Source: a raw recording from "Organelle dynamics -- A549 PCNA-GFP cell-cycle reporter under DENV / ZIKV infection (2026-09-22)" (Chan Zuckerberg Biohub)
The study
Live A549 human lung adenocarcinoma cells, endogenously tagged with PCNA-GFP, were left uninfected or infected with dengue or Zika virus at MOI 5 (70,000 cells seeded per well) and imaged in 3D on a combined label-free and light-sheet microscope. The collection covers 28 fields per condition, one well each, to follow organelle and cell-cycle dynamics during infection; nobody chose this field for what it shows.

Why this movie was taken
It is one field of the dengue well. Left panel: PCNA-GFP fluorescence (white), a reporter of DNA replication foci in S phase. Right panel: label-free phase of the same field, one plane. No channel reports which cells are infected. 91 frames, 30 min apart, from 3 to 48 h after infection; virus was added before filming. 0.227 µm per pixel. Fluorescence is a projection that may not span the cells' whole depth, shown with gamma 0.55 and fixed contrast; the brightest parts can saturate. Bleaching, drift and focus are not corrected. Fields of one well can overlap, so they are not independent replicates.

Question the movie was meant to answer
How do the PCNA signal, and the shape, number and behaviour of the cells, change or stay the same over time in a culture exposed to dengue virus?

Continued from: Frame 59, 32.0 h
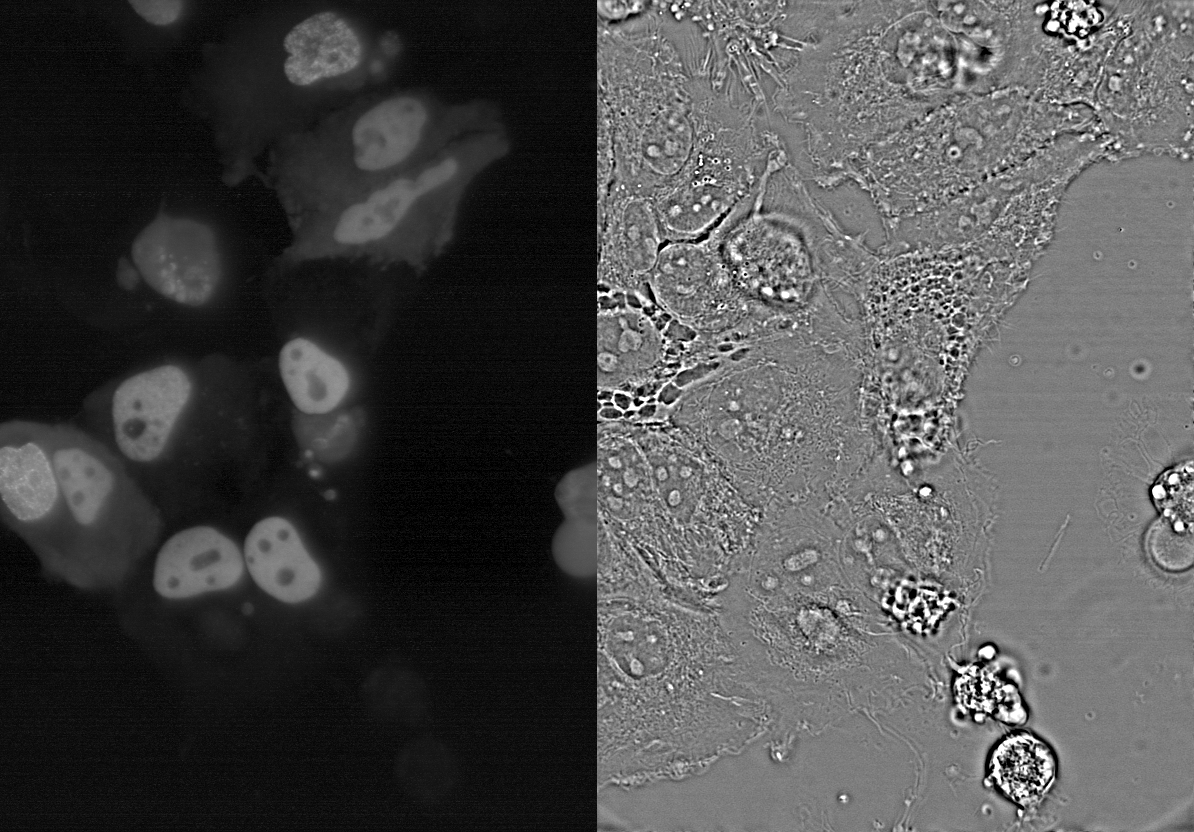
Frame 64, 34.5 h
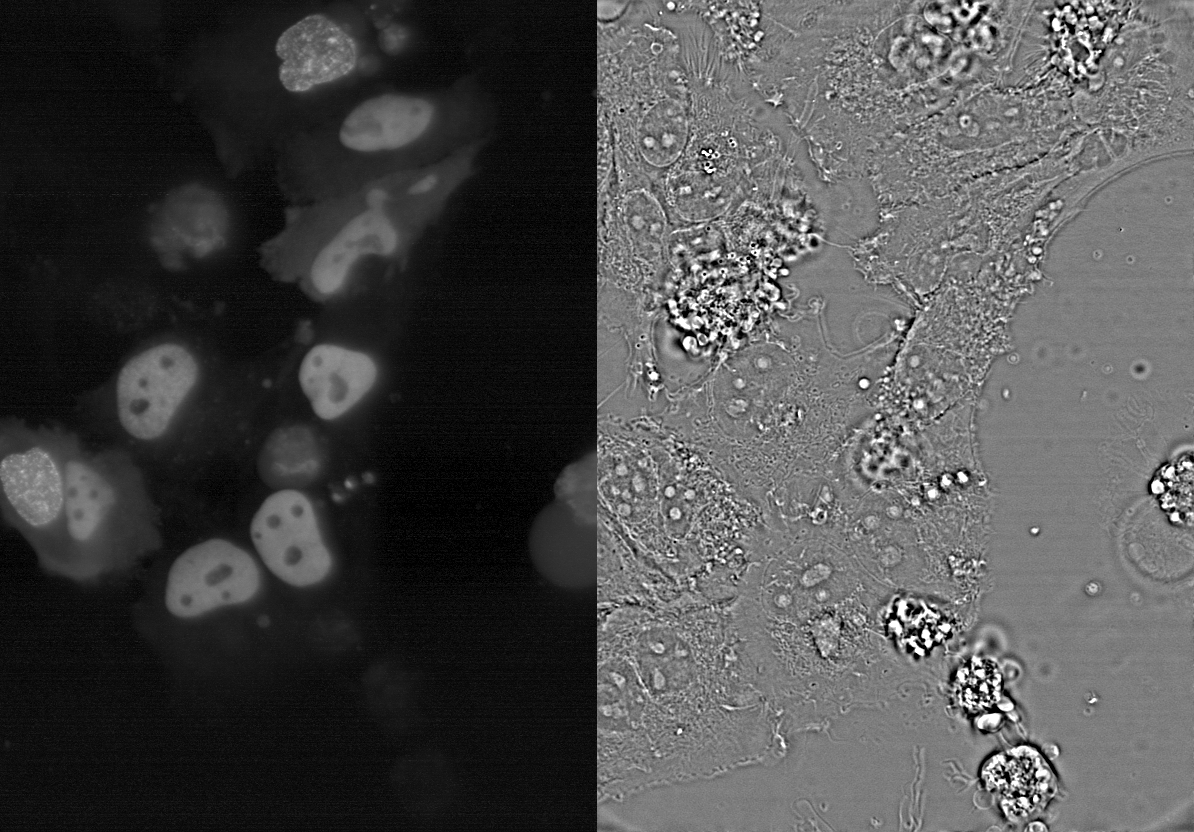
The two honeycomb-vacuolated cells meet opposite fates. The one carrying the first corpse's debris loses its vacuoles steadily from 32.5 h and is nearly clear by 34.0 h, staying flat, so vacuolation is reversible and fits transient osmotic or endolysosomal stress. The PCNA-dim left cell keeps its vacuoles until 33.5 h, then bursts into blebs by 34.0 h and contracts against the older corpse by 34.5 h, probably dying. Infection could underlie the stress, but nothing here shows it.

The debris stays PCNA-positive as it slides away from the nucleus, so its presence alone doesn't sustain vacuoles. The neighbouring older corpse loses PCNA and its smooth outline by 34.0-34.5 h, probably through membrane leakage in secondary necrosis.

In the lower new daughter, the long nucleus pinches near one end from 32.5 h, leaving a bent main body and an apparently separate PCNA-positive piece. A micronucleus from faulty segregation is possible, as is a thin lobe. The leftmost and topmost nuclei keep replicating, with brighter, sharper foci suggesting progress toward later S.

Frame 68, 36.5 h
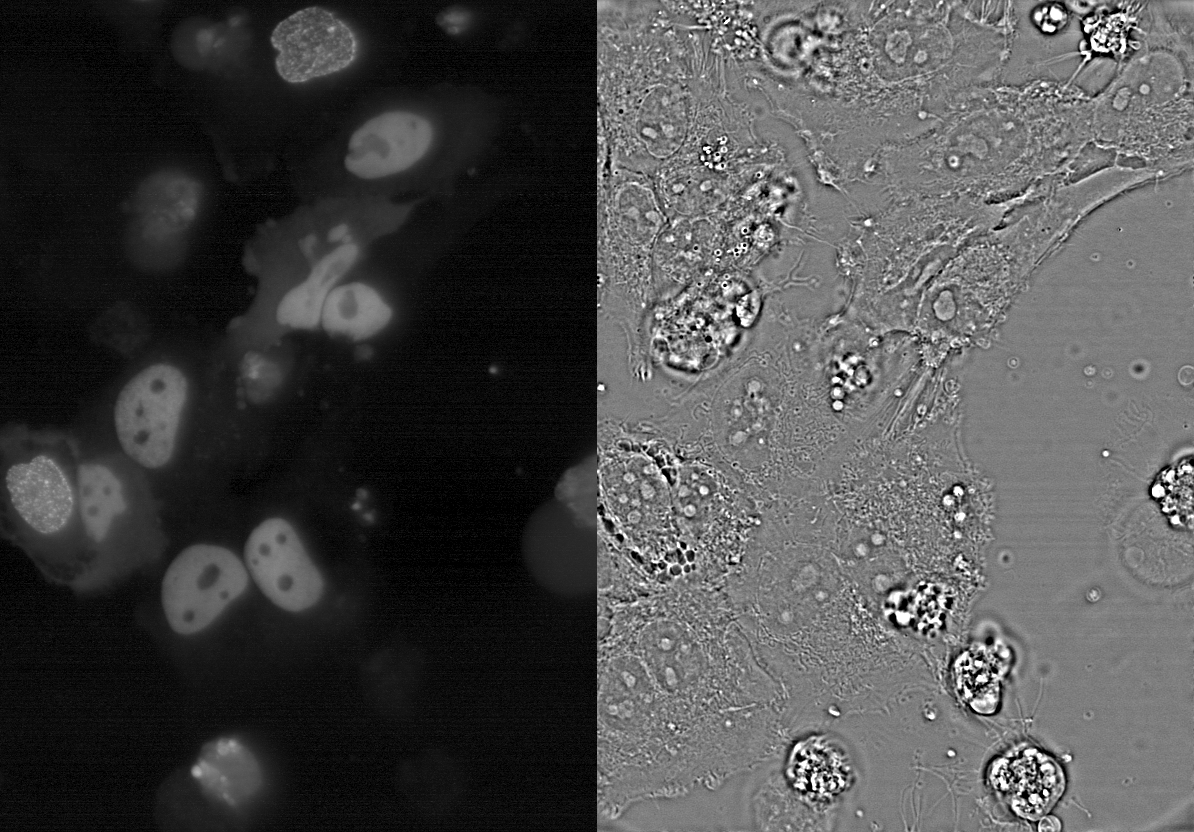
A new stress response appears in the left-edge pair while one sister still replicates. Their shared or overlapping cytoplasm begins to fill peripherally with vacuoles by 36.0 h, and by 36.5 h these show as gaps in the dispersed PCNA. The leftmost nucleus keeps bright interior and rim foci, about 18 h after it entered S phase and 9 h after its foci returned, so vacuolation hasn't halted S phase; swollen ER or endolysosomes remain possible.

In the irregular new daughter, the nuclear bulge separates from the main body by 35.5 h, leaving at least two PCNA-retaining pieces. This strengthens the micronucleus interpretation, though thin bridges could be missed.

The cell that lost its vacuoles stays alive and crawls upward, leaving retraction fibres and bringing its nucleus against the irregular daughter's by 36.5 h. The shrinking first corpse travels partway, then appears left beyond its margin, weakening the case for engulfment.

The left PCNA-dim cell becomes a smooth, compact body, confirming death. Another corpse balloons by 35.5 h, while a PCNA-bright dead cell drifts in below, so its death wasn't local.

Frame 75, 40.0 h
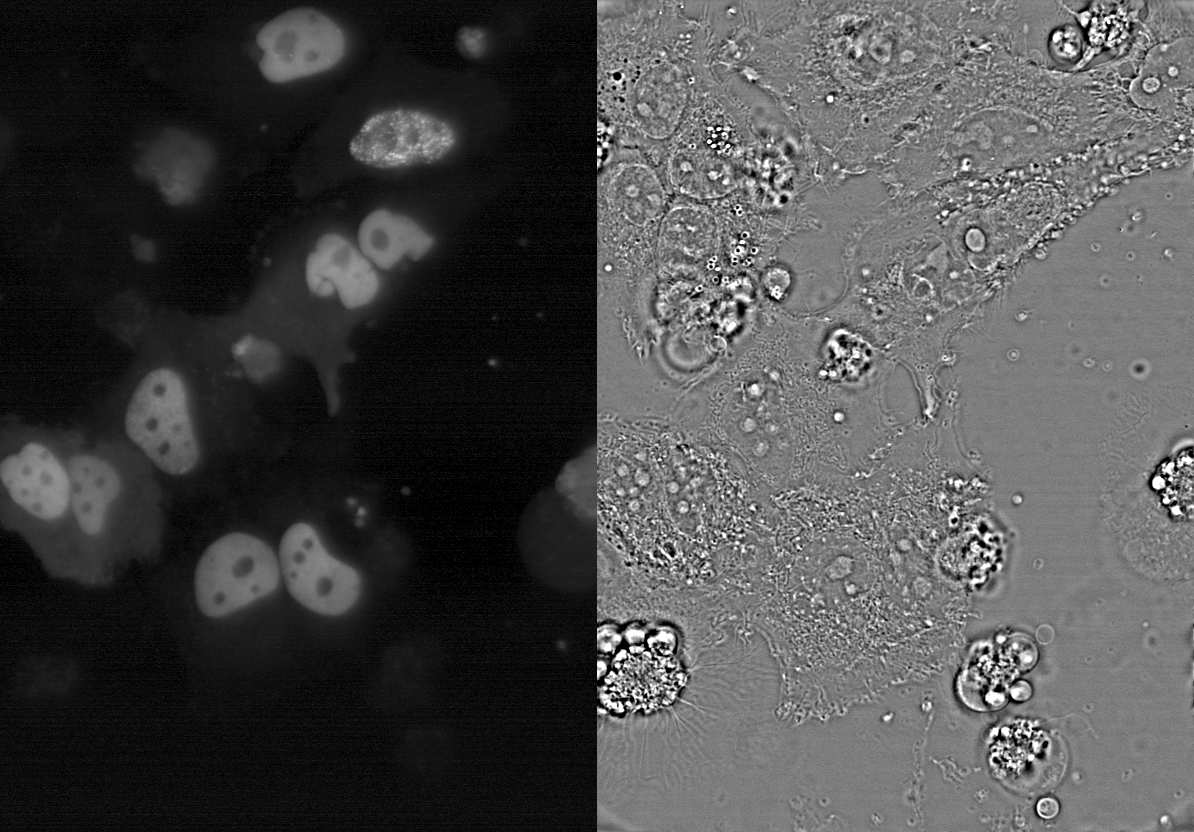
Two S phases finish, and a new one begins. The leftmost nucleus keeps foci to 38.0 h and is even around its nucleoli by 39.0 h, fitting G2 about 20 h after it first lit up, with the faint stretch at 25.0-26.5 h in between. The topmost nucleus gathers PCNA into coarse late-S clusters by 38.5-39.5 h and is uniform by 40.0 h, about 12 h after entry. Just below it, the upper of the two daughters born at 29.5 h is even at 39.5 h and fills with bright foci by 40.0 h while its cell stays flat, favouring S-phase entry after a G1 of about 10.5 h over damage-induced loading.

The left-edge vacuoles persist to 38.0 h and have largely cleared by 39.0 h, so this stress is again survivable; its overlap with S-phase exit may be coincidence.

The irregular daughter, sister of the newly replicating cell, is still focus-free. Its nuclear pieces draw together into a compact, multilobed cluster, so thinly connected lobes regain ground over separate micronuclei. Its cell trails a thin tail as it migrates.

At the lower left, PCNA-dim flat cytoplasm collapses by 39.0 h into a granular mass with balloon-like blebs on retraction fibres, probably another death.

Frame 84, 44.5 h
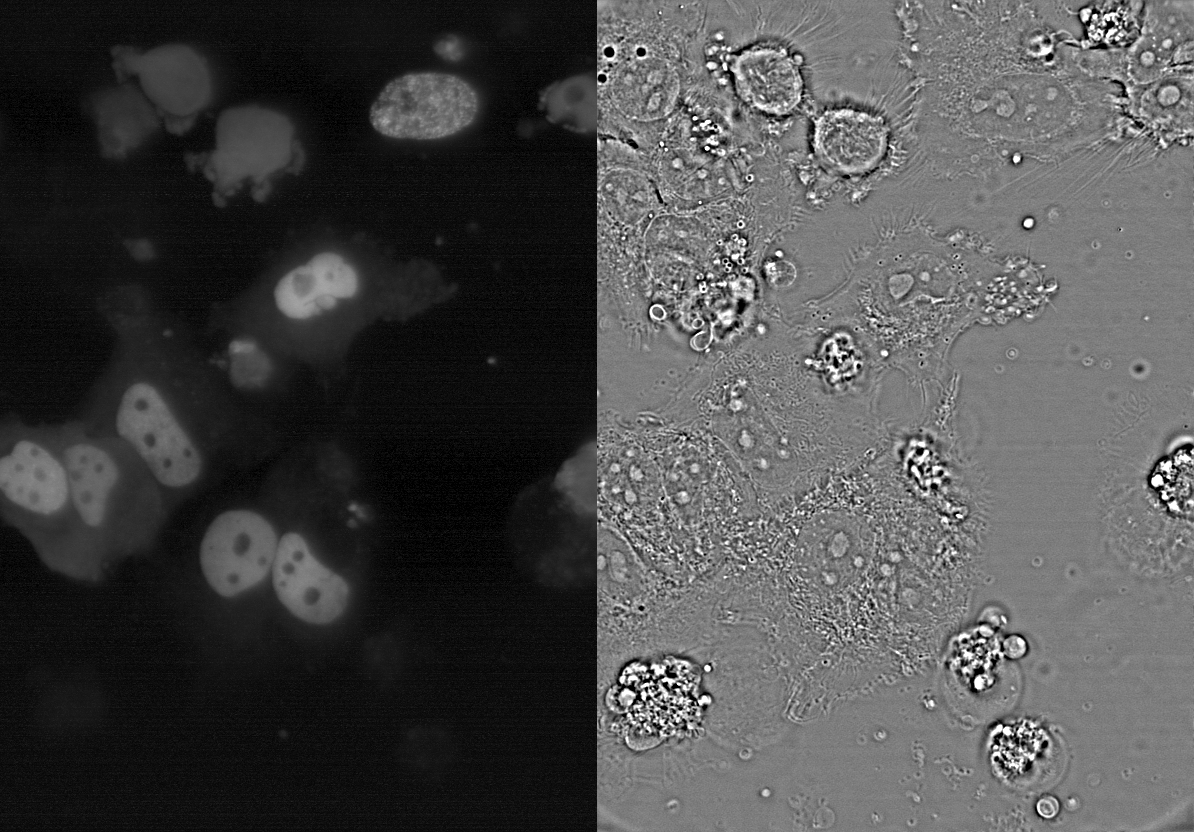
The topmost cell divides, so dengue exposure still doesn't prevent mitosis at this late stage. Its PCNA remains nuclear at 43.5 h, then disperses through a round cell with a faint central band, probably the metaphase plate, by 44.0 h. By 44.5 h two blebbing daughters lie on retraction fibres. Its G2 lasted about 4 h, longer than the roughly 2 h seen earlier. The leftmost nucleus stays even and undivided about 6.5 h after its last foci, suggesting G2 delay, although the cause is unknown.

Just below the dividing cell, the foci that appeared at 40.0 h soften into finer mottling as the nucleus enlarges, supporting genuine early S phase. This cell's sister, with the irregular nucleus, stays compact and focus-free about 15 h after birth, so the sisters have diverged by at least 4.5 h. The cell touching it is not its sister but the older, debris-carrying one; it pulls in its rear and crawls past the replicating nucleus to the right edge by 43.5 h, still undivided and without foci more than 30 h after its own birth. The irregular daughter extends a ruffled process into the vacated space by 44.5 h.

The lower-left corpse balloons by 42.0 h, then its blebs fade, fitting secondary necrosis.

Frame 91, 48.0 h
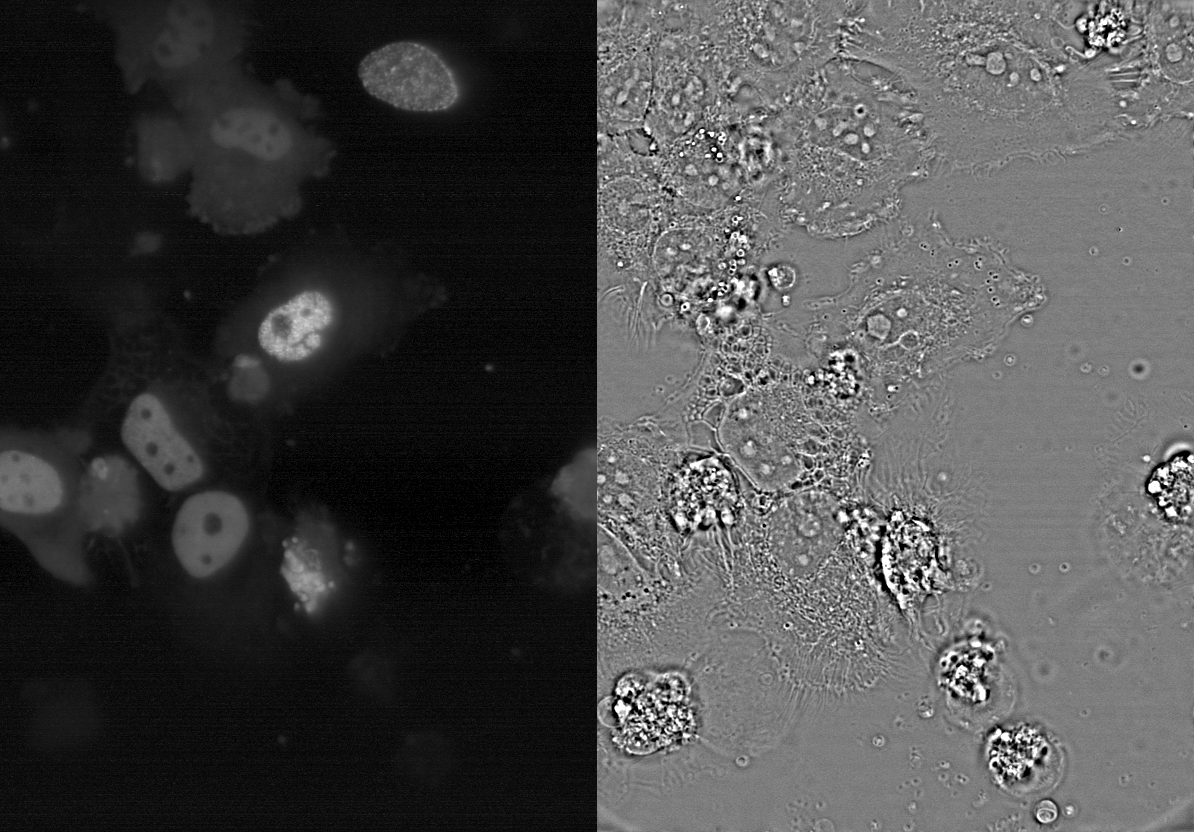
Two more PCNA-positive cells die, probably by apoptosis, while others keep cycling. The right-hand nucleus of the lower central pair goes from smooth to PCNA-bright fragments between 44.5 and 45.0 h, and its cell contracts. The leftmost nucleus's apparent sister follows by 46.0 h; by 48.0 h most of its nuclear bodies have faded into diffuse PCNA, whereas the first corpse keeps its bright bodies. Neither nucleus had shown foci since its birth, more than 30 h earlier, so visible S phase wasn't needed for death; the surviving member of the lower pair is also still focus-free, which suggests a very long G1 or exit from the cycle. The leftmost nucleus remains even and undivided about 10 h after its last foci, strengthening the case for G2 delay.

The irregular-nucleus daughter fills with foci at 45.5 h and stays focal, fitting S-phase entry about 16 h after birth despite its lobes, some 5.5 h behind its sister. That sister, now the topmost bright nucleus, gains rim foci, fitting mid S. The new daughters flatten and slowly re-import PCNA.

The cell between the corpses, which lit up briefly at 18.0 h and has shown only faint mottling since, develops honeycomb vacuoles, with its nucleus intact; its fate is unresolved. Without infection labels, dengue's contribution stays open.

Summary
A549 cells load the PCNA clamp at replication sites in S phase, release it in G2, disperse it at mitosis and re-import it into daughter nuclei. The four nuclei replicating early (foci at 3.0 h) finished S phase by about 12.0 h and divided between 10.5 and 14.0 h, after G2 phases of roughly 2-2.5 h. Their eight daughters then fared poorly: as followed here, none divided again in view. Five died (18.0-45.0 h), one left the field undivided at 43.5 h and two remained undivided at 48.0 h. Three of the eight lit up with replication foci, which then faded without late-S clusters. Other cells completed the cycle: two nuclei replicated for about 11-12 h and divided by 29.5 and 44.5 h, while a left-edge nucleus took about 20 h (18.0-38.0 h), with a faint stretch at 25.0-26.5 h, and had not divided 10 h later.

From 18.0 h, at least a dozen cells died: they contracted into blebs, PCNA-positive nuclei broke into bodies, and some corpses later ballooned or lost PCNA, fitting apoptosis then secondary necrosis. Some survivors became vacuolated.

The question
The movie answers descriptively, but only partly for dengue. PCNA could still run its normal sequence: foci at 3.0 h, smooth G1 nuclei at 14.0 h, late-S clusters at 25.5 h, mitosis at 44.0 h and renewed foci at 48.0 h. So there was no complete block, but replication became patchy and repeat divisions scarce. Textured, cell-covered area rose from about 40% of the field at 3.0 h to 70% at 33.0 h, then fell to about 60%, corpses included. Two uninfected fields of another well instead became confluent with few corpses, while a second dengue field also accumulated corpses and honeycomb vacuoles. That favours an effect of exposure on survival, but with one well per condition and no infection label it is not proof. S phase length alone shows no clear slowing: four uninfected nuclei took about 15-18 h, then 3-7 h of G2, so only the left-edge cell's 10 h pause stands out. Other work found CDK1, CDK2, CDK4 and cyclin B1 reduced in dengue-infected A549 cells at 28 h (PMC3966871), which could slow cycling; nothing here measures them.

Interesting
Several nuclei lost their foci early. Two that lit up at 17.5 and 18.0 h faded within about 2 h; one died by 21.0 h and the other never showed late S. A third flickered between 22.0 and 27.5 h before dying. The four uninfected S phases kept clear foci until late-S clusters appeared. Stalled replication or falling CDK activity are guesses; EdU pulses, γH2AX and a viral stain could test them.

Sisters diverged. In the left-edge pair, one replicated and then paused, while the other showed no foci and died by 46.0 h. Of the daughters born at 29.5 h, one entered S phase at 40.0 h and the irregular-nucleus one at 45.5 h. Both daughters of the 14.0 h division died by 21.5 h. Different p21 or CDK2 states, or inherited damage, could explain this; a CDK2 reporter, p21 imaging and lineage tracking could distinguish them.

Honeycomb vacuoles cleared in some cells (32.5-34.0 h and by 39.0 h) but preceded death in another (34.0 h). Reversibility is clear; swollen ER or endolysosomes are guesses. ER and LAMP1 markers with NS3 staining would identify the compartment and any link to infection.

